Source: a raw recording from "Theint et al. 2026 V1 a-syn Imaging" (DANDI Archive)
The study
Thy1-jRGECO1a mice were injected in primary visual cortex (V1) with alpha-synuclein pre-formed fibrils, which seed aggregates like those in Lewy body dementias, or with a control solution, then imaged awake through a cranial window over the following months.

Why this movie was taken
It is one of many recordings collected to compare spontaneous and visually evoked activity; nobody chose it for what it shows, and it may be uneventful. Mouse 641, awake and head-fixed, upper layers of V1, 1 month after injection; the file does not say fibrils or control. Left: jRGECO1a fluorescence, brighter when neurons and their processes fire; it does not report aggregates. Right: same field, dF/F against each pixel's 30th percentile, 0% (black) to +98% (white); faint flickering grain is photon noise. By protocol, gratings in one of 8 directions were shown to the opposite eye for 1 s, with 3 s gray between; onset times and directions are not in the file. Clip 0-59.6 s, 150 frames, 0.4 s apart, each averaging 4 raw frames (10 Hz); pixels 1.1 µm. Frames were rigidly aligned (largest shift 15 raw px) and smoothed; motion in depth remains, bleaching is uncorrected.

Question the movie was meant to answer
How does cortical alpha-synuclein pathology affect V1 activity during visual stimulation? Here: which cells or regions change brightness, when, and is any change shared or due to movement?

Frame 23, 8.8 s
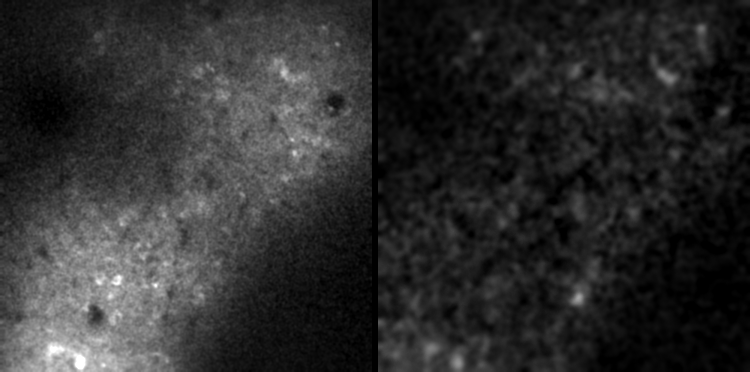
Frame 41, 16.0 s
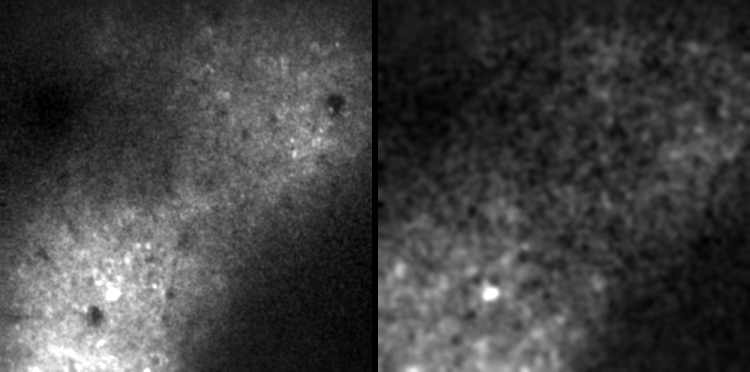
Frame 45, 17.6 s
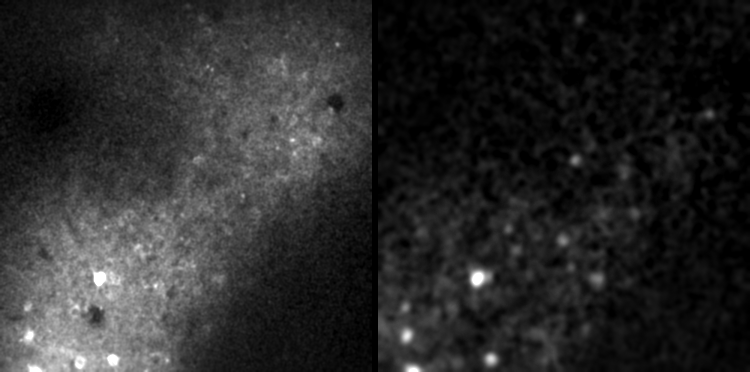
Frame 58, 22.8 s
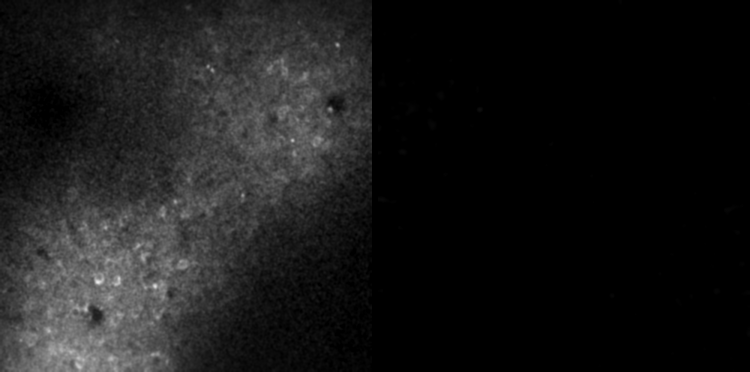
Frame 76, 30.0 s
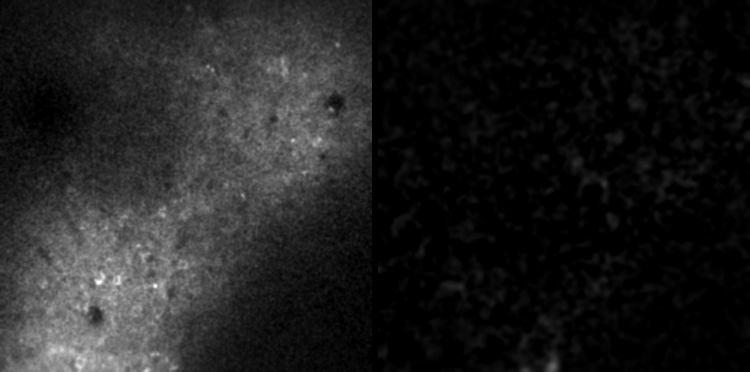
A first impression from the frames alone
Firing of beat-following cells may repeat after 32 s, the length of eight 4 s trials. Seen: the soma beside the hole fires at 8.4 and 11.6-12.4 s, then at 40.4 and 43.6-44.4 s, each about 32 s later, and is quiet near 4, 16, 36 and 48 s. A burst near 19.6 s (earlier measurement) has only a faint counterpart at 52.4 s. The lower-margin ring is up at 8.4, 20.4, 40.4 and about 52 s, and an inner-margin soma at 8.4 and 40.4 s. Background: eight directions x 4 s = 32 s. Inference: if directions were shown in a fixed order, a direction-selective cell would repeat at this lag, so the missing stimulus order might be recoverable from the activity. Against it: the soma beside the hole is bright at 0.0 s but was not reported at 32 s (a movement frame), only about seven trial pairs exist, and any beat-following cell has many chances to match.

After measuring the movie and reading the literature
A 32 s repeat: clear only in another mouse
In this movie one cell's bursts look as if they repeat after 32 s but chance cannot be excluded; in one of three other grating recordings, from another mouse, 19 of 97 cells repeat after 32 s, as expected if eight grating directions were shown in the same order each round.

The reader saw cells beside a vessel-like hole firing at moments 32 s apart and asked whether eight directions, 4 s each, were shown in a fixed order. No stimulus log, full-length recording or Methods could be examined, so the cause stays an inference.

The main cell is real. The soma beside the hole fires at 0, 8.4, 12, 19.6, 40 and 44 s, and weakly at 52.4 s. Three of four early bursts have partners 32 s later. The burst at 0 s has none; its partner would fall in a movement with loss of focus, and because this indicator decays within 110-180 ms in such mice, a hidden burst might leave no trace. The other two examples fail: the lower ring rises modestly at nearly every beat, and the inner-margin flashes lie 16 pixels apart.

One cell with seven trial pairs cannot decide this: p is 0.06 for lag 8 and 0.33 once other lags are allowed. Across 102 somata lag-8 z is 0.7-2.4, while a black-screen movie without gratings reaches 2.1-3.2. The opposite-direction pattern is also absent here (p 0.66). For this movie the claim is not established.

The same test gives a clear answer in 1 of 3 other grating movies. In mouse 284, 19 of 97 cells repeat with r above 0.4 at 32 s, against 0-5 at other nearby trial lags, and the population curve peaks at exactly 32.0 s. All seven trial pairs contribute, and the effect survives removing the 40 most active cells. It leads in three of four quadrants; in the fourth, lags of 16 and 48 s are higher. Similarity is higher four and twelve trials apart than two, six or ten, even with lag 8 left out (p 0.0003), as orientation-tuned cells would give if opposite directions were four trials apart. Movement, focus, pixel noise and frame averaging do not explain it. Against it, trial-binned tests are weaker and an event-pair test missed it (p 0.16).

It does not generalise on this evidence. Mouse 649 is negative although a moderate planted repeat was usually detectable, and the later recording of mouse 641 is inconsistent. Orders may have differed, or tuned cells were too few.

The biology is ordinary: tuned V1 cells respond again when their grating returns, as in the nearest paper opened. Other studies randomise the order. What is left is a practical point about one file, which the stimulus script would settle.

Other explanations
1. Main-movie match is chance among many beat-following cells (about 60%). For: p 0.33 after lag choice; a black-screen movie matches its lag-8 z; 2 of 3 named cells fail. Against: partner ranks; 5 of 102 cells exceed r 0.4 at lag 8 against 0-2 at lags 4-7 and 9, although 13 do at lag 10.
2. Order differed between recordings (random in some) (about 45%). For: rec_16236134 negative, where planted repeats in 20% of cells at r 0.6 were found 86% of the time. Against: none direct; untested without logs.
3. Same fixed order everywhere, masked by movement or few tuned cells (about 35%). For: power in the main movie was only 39% for the same planted repeat, 34% in rec_16236128. Against: rec_16236134.
4. Movement, focus or processing. Motion and focus correlations at lag 80 in mouse 284 are -0.20 to 0.06 and pixel-noise correlation there is no higher than at lags 70-90. The repeat is present in odd and even frames separately, so the 4-frame averaging does not make it; rigid alignment, smoothing and contrast have no 32 s period (inference). Excerpting leaves only 7 trial pairs, which can create chance repeats: enough for the main movie and controls, unlikely for mouse 284 (under 5% there). In the main movie focus falls near 7, 17, 31 and 47 s and does confound.
5. Spontaneous slow rhythm. For: bump in rec_16236303 (p 0.009). Against in mouse 284: larger, spread over many cells, with the lag-4 and lag-12 pattern. About 8%.

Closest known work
Nearest, PMC6181368 (opened): Thy1-jRGECO1a mice, two-photon V1, gratings in 8 directions, tuned cells, single trials and 5-trial averages. Same: indicator, area, stimulus type, repeatable tuned responses. Differs: anaesthetised mice, directions known. Left as new: only that an unlogged order seems to repeat in one file of this dataset. Its half-decay of 110-180 ms also means a burst lost in the 31-32 s movement could leave little tail.
PMC6448874 (opened): 8 directions, 5 repeats, pseudo-random order unique to each experiment. Same: tuned repeatable responses. Differs: random, logged order; a fixed order cannot be assumed.
PMC10849505 (opened): trained visual sequences in mouse V1, decoded with labels. Same: ordered stimuli. Differs: learning study, known stimuli.
PMC8643497 (opened): alpha-synuclein and cortical two-photon activity; no grating stimulation in the passages found.

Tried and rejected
Trial-vector correlation with trial permutation: lag-8 p 0.06 (main), 0.03 (mouse 284), 0.97, 0.056; not decisive, since results depend on window and normalisation (a check medians 0.106, 0.005, 0.61, 0.60). Fisher combination p 0.029: not relied on, one movie drives it. Event-pair test: no significant lag-8 excess in any grating movie, mouse 284 included. A 10-s detrend raised z in black-screen controls too (2.8 and 1.8); rerun with other detrending. Opposite-direction contrast in a check included lag 8 itself, so it was rerun without it: it holds in mouse 284 (p 0.0003), not in main (0.66), rec_16236134 (0.45), rec_16236128 (0.77) or controls (0.17, 0.29). My earlier statement that lag 8 led in all four quadrants was wrong: it leads in three.

